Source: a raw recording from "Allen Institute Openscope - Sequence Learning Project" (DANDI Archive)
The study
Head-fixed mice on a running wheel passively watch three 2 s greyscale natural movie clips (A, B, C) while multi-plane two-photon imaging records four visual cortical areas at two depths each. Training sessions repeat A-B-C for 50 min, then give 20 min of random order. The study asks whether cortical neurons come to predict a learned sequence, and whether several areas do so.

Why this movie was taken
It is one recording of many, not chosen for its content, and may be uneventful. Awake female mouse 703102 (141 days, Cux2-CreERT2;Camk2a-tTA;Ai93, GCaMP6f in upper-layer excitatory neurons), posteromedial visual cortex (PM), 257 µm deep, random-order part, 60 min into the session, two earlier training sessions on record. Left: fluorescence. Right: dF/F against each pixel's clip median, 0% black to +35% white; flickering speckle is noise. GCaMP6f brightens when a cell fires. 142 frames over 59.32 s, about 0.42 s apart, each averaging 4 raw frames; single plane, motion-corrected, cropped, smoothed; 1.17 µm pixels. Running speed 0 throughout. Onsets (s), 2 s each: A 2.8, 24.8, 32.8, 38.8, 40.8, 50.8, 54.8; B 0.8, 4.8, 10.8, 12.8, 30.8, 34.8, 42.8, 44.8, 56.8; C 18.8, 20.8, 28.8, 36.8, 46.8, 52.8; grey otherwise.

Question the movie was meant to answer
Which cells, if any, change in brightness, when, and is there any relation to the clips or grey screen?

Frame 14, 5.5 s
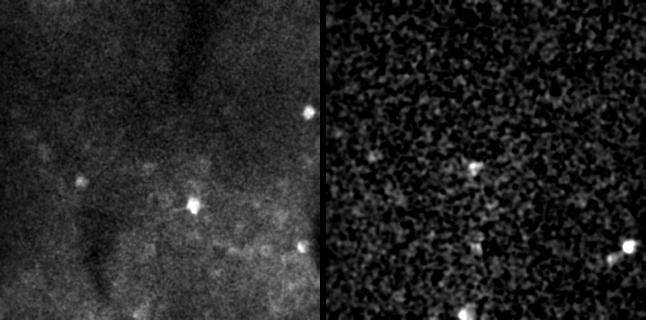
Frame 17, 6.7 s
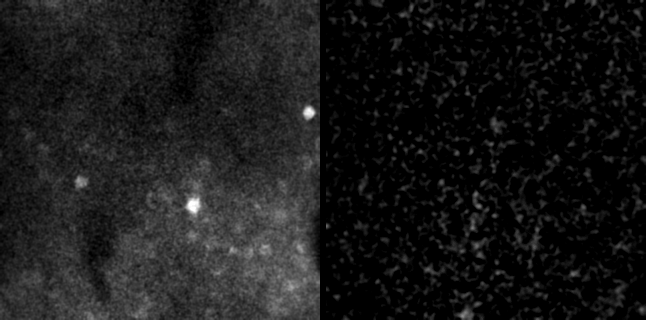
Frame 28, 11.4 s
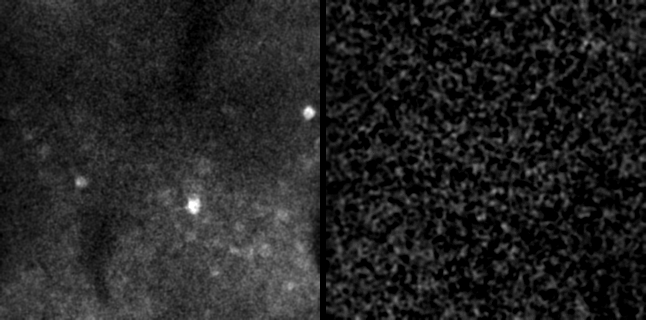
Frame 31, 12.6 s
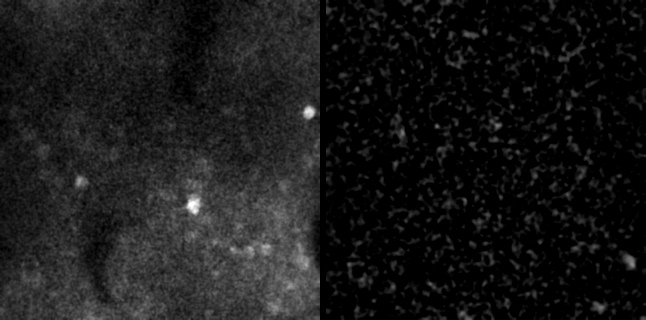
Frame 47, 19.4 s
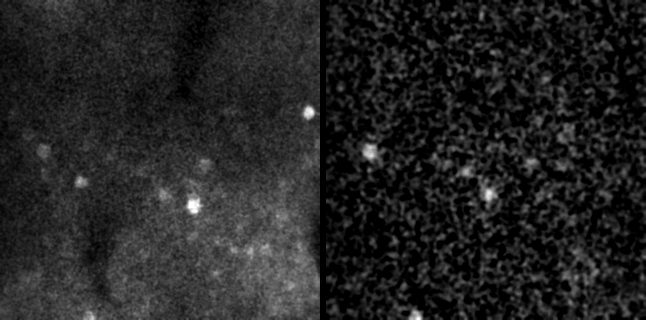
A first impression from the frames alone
One PM neuron becomes active around the end of all seven A clips. Seen: the soma rises about 1.7-2.1 s after A onset in every A (4.6, 26.5, 34.5, 40.8, 42.5, 52.6, 56.8 s), whether B, A, C or grey follows; other activity in B or C is carry-over from a preceding A. Known: visual neurons can lock reliably to one natural-movie feature. Inference: because A was trained to precede B, a late rise that outlasts A could be late-A content, a clip-boundary signal specific to A, or expectation of B. Its reliability stands out in a field that is otherwise irregular. The later session in which this soma did not respond to A makes drift of the response a further question.

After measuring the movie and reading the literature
One neuron fires late in every clip A
In this one-minute recording a single mouse visual-cortex cell lit up near the end of all seven showings of clip A and at no other time; the simplest reading, not directly tested, is that it responds to something shown late in that clip, which is ordinary for such cells.

Not tested here: which image drives the cell, and whether training matters. Clip content, pre-training and untrained recordings were unavailable. Against a stable response: the same registered soma showed none in 0 of 5 A's a week later.

What is seen is firm. A soma in PM beside the right-hand dark vessel brightens near the end of 7 of 7 A clips, and all 7 of its events are there, 1.7-2.0 s after A onset, at 18-67% over 3% noise. B, C and grey do not drive it; what remains in the next slot is calcium decay. Across 27 analysis settings no event falls elsewhere, although four strict settings detect 6 of 7. No circular shift approaches the result.

Processing is unlikely to have made it. Averaging four raw frames blurs onset by 0.42 s but cannot select clip A; the clip-median baseline scales amplitude only; the result holds without neuropil subtraction. Residual motion, global light and vessel brightness do not follow it, and the event image is soma-shaped. The minute is an excerpt, so reliability over the full 20 min is unknown.

Timing limits the cause. Common calcium onset fits at 1.60-1.70 or 1.80-1.95 s, depending on whether stamps mark frame centre or start. Both precede the cut, though two single trials could begin at 2.1 s under the latter. The event occurs whether B, A, C or grey follows; larger peaks before B are not significant (p=0.14). Late-A content is the simplest inference. A cut response or learned expectation of B is not excluded.

Such locking is ordinary here. In 4 of 5 other movies a blind search finds ROIs at F>=0.7 (6, 16, 14, 1), against 0-1 in shifted nulls; in LM and V1 these cover early to late latencies. The main movie has 2 of 19; the later PM movie 0 of 22.

A fainter neighbour 25 µm away rises around the end of A, 6 of 7 above 4 SD, and in 3 of 5 A's a week later; the stricter blind search credits it with 4/7 and 2/5, and it also fires once in B. The target's absence that day coincides with lower soma contrast, a 6 µm depth difference and little locking in the whole field, so drift is not shown.

No paper for the dataset was found. The nearest opened, PMC8397750, describes time-precise, gain-variable episodes in V1 during repeated movies; PMC10619982 reports movie-fields in AM-PM. What is new is one instance, so interest is low.

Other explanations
1. Learned expectation of B, about 7%. For: A preceded B in training; the rise is near the end of A; mean peak larger before B by 18 points (4 vs 3 trials, p=0.14). Against: same event before A, C and grey; equally locked ROIs at early and middle latencies of all clips. The late-C LM cell is not evidence against it, because repeated A-B-C may also make C predict A. Needed tests (pre-training, untrained, truncated A) could not be run.
2. Response to A's offset or cut, about 12%. For: onset is close to the boundary; with frame-start stamps single-trial fits for A 38.8 and 54.8 extend to 2.1 s. Against: common fit is before 2.0 s; A 2.8 and 50.8 begin by 1.85 s; no response at B, C or grey ends.
3. Light, motion or neuropil artefact, under 1%.
4. Chance or selection, under 1%.
5. For the missing response on day 7: drift, changed plane, few trials, or a session with little locking. Soma/surround contrast fell from 1.155 to 1.052, depth differs by 6 µm, and 0 of 22 ROIs reach F>=0.7 there, so drift of this cell is not shown.

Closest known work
Nearest: PMC8397750 (opened, passages read): excitatory mouse V1 cells give sparse episodes, precise in time within a repeated natural movie, with gain unstable over weeks. Same: fixed time, variable amplitude, weaker on another day. Differs: V1, no sequence training. What is left as new is only the instance: one PM cell, a 2 s clip in random order after A-B-C training.
PMC10619982 (opened, passages read): 97% of AM-PM units are movie-tuned, with short movie-fields. Same: cells of the PM region firing at one movie segment. Differs: electrophysiology, no trained clip order.
PMC8397766 (opened, passages read): V1 movie responses drift, gaining and losing peaks. Same: a peak absent later. Differs: many registered cells over weeks.
PMC10849505 (opened, passages read): trained grating sequences in V1 L2/3; raised activity at an omitted element, little evidence of error for wrong order. Closest to the expectation reading; differs in stimulus, area and test.

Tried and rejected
Amplitude by following stimulus: p=0.14, 7 trials, not evidence. Light, motion and vessel coupling: none (a check stopped on an index error and was rerun). Early-A cell at (255,200), active before the target in the first A: active in 1 of 7 A's, so no within-clip chain. Day-7 loss as drift: not separable. Using the late-C LM cell against expectation of B: dropped, since C may predict A. Source-paper search: nothing.

